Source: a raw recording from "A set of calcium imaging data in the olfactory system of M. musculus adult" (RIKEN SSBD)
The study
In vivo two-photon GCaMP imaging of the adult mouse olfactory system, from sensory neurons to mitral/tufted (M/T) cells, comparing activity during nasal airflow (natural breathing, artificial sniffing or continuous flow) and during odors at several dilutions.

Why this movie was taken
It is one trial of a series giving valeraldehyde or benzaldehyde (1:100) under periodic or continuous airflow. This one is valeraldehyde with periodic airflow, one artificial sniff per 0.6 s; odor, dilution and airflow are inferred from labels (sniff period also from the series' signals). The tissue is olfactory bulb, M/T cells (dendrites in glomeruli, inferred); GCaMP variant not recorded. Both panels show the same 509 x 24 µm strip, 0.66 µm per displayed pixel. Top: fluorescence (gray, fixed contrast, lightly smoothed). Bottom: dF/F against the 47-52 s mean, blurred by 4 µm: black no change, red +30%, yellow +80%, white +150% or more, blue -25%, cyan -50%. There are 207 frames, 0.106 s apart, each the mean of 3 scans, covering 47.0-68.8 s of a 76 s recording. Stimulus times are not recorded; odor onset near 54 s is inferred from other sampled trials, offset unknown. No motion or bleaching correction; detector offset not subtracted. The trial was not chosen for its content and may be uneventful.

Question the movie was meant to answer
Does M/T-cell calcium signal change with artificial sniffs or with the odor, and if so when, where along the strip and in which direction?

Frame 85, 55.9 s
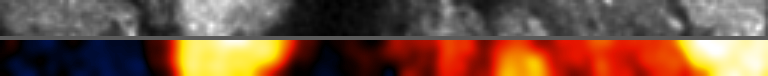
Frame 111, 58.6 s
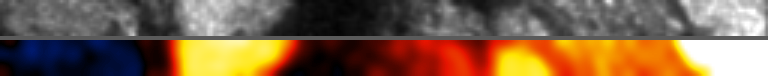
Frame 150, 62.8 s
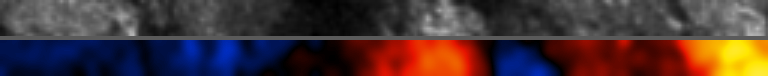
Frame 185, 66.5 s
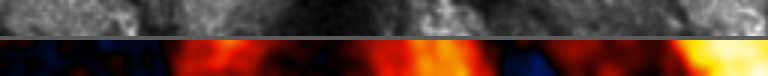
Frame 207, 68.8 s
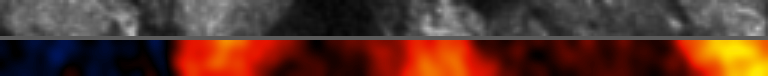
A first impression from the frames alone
The steadiest odor responder undershoots for about three seconds, loses its sniff response, then overshoots and is still growing when the movie ends. The kymograph shows this patch decaying smoothly to its mean by about 61.8 s, then staying below it (about -10 to -15%) with weak sniff modulation until about 65 s. Sniff peaks then return and increase to about +35% by 68.8 s, with even the trough at or above the mean. Bleaching could cause neither the recovery nor the overshoot. A slow undershoot followed by facilitation suggests at least two after-effects of different duration, for example a fading inhibition or adaptation that uncovers a longer-lived rise in gain like the one the far end shows earlier. That shared hidden gain change is inference.

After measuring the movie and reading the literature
Smell-activated patch dips, then climbs after odor
After a roughly six-second smell response ends, one patch of the mouse smell centre falls about 10-20% below its resting level and follows the air pulses less for a few seconds, then climbs back up; the dip appeared in all three trials with one odor and none of three with another, while a climb above resting level appeared in five of the six trials.

The first reader saw a patch, presumably one glomerulus of mitral/tufted dendrites, dip below rest after odor, lose its response to air pulses, then climb past its starting level. The pixels support this for the patch's total signal. It is below baseline for 3.6 s, reaching -23%, while pre-odor windows vary from -1 to +4%. Sniff modulation falls from 0.26-0.33 to 0.05-0.11, then returns at 0.44-0.50. Focus, motion, bleaching and repeated frames do not explain it.

One test weakens it. Subtracting the left patch's relative change halves the dip to about -10% in both periodic valeraldehyde trials, and leaves no loss of sniff modulation. The dip still exceeds pre-odor variation. Whether the left patch is contamination or its own response is unknown, so the dip is firmer than the lost sniff response.

The other movies separate what the reader joined. The dip occurs in 3 of 3 valeraldehyde trials, one with continuous airflow, and in 0 of 3 benzaldehyde trials. Benzaldehyde excites this patch less, so odor identity and response strength are confounded, and within valeraldehyde the stronger of the two periodic responses gave the shallower dip. A sustained late rise occurs in 5 of 6 trials; movie 21 returned only to about +3%.

The rise is not simply increased sniff gain. In 2 of 2 periodic benzaldehyde trials the mean climbs about 30% while sniff modulation ends near half its pre-odor size, and with continuous benzaldehyde airflow the mean reaches +59%. In 2 of 2 periodic valeraldehyde trials both mean and modulation end higher. The far end stays elevated after valeraldehyde with pulsed air but not in the single continuous trial. A gain change shared by the two places is therefore unlikely.

What is seen is a repeatable, odor-dependent after-response in one patch. That it comprises two processes is inference, and the cause is untested. Sensory-neuron adaptation with residual odor and inhibition within the bulb fit about equally well. Blank trials, a measured odor trace and imaging of sensory terminals would decide.

The nearest paper opened, PMC13066794, already reports inverted, odor-specific post-odor activity lasting seconds in mouse mitral/tufted glomeruli; PMC8474650 reports a minority of output glomeruli with off-related dynamics. What remains is the single-patch time course and the mismatch between tonic level and air-pulse response. The source paper could not be opened, and all six movies appear to show one strip, so nothing is replicated across animals. I rate it a new case of a known kind.

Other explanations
1. Sensory-neuron adaptation plus lingering odor in tubing or mucus (0.4). For: adapted input gives a dip and weak sniff response, then recovers while residual odor drives a rise; C and F stay active after valeraldehyde with periodic air. Against: F is -0.08 after valeraldehyde with continuous air (1 trial), so residual odor would have to clear differently by flow mode.
2. Inhibition or intrinsic hyperpolarisation in the bulb (0.35). For: patch-specific, seconds long, neighbours change in opposite directions. Against: no direct evidence; input unseen.
3. Persistent sniff-gain increase shared with the far end (first reader; 0.1). For: total sniff modulation ends above its pre-odor value in 2 of 2 valeraldehyde periodic trials (0.47 against 0.30; 0.52 against 0.39). Against: it falls in 2 of 2 benzaldehyde periodic trials despite a raised mean; a rise occurs without pulsed air (movie 18); B and F dissociate across airflow modes.
4. Shared neuropil or out-of-focus signal (0.15 as a main cause of the sniff-response loss). For: subtracting A removes that loss in 2 of 2 valeraldehyde periodic trials and halves the dip. Against: the dip remains outside the pre-odor range; subtracting the dark gap changes nothing; in the main movie B's total modulation (0.10) falls below A's (0.15), so the loss is not A's own decline.
5. Focus drift, motion, bleaching, processing (under 0.05). Against: checks. B's own texture correlation falls to 0.64-0.84 in the valeraldehyde dip, which goes against perfect stability; I read it as uneven dimming because A and D stay at 0.95 or more.

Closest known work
Nearest: PMC13066794 (opened; iScience 2026). Two-photon imaging of mouse mitral/tufted glomerular dendrites, 5 s odors. Same: post-odor activity inverted relative to the odor response across glomeruli, odor-specific, lasting seconds. This already covers the general kind of effect. Left as new: the course in one patch of dip, reduced air-pulse response and later rise under controlled airflow, with the rise not matched by sniff modulation under benzaldehyde. I read only parts of this paper.
PMC8474650 (opened): 62 of 500 output glomerular measurements have complex dynamics, including on plus off responses and an off increase followed by suppression, not seen in input. Order and sniff response differ.
PMC4585128 (opened): 30 s odor reduces later responses for minutes, attributed to peripheral adaptation; much slower.
PMC8059884 (opened): varied glutamate dynamics; suppression of output mostly present in input, which supports rival 1.
PMC3578271 (opened): OFF and inhibited juxtaglomerular cells.
PMC3610170 (opened): apparent offset responses from sniff bursts in awake mice; less likely with fixed artificial sniffs.
PMC3761593 (a 2013 PNAS odor-afterimage paper, id from memory) was not in the collection.

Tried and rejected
Rejected as causes: focus or motion drift, dark-gap contamination, duplicated frames, display black level as source of the effect, though not of its size. Averaging three scans per frame and smoothing cannot create a dip lasting seconds in one outlined patch; the dF/F baseline window (47-52 s) does not create it, since other pre-odor windows agree. The excerpt ends at 68.8 s, so peak and duration of the rise are unknown.
Abandoned claims: a large phase advance (a fixed 1.66 Hz fit caused most of it; refit at 1.671 Hz); strict scaling of dip with response (trial 24 goes against it); a rise in all trials (movie 21 goes against it). The first registration attempt failed and was redone in a check.

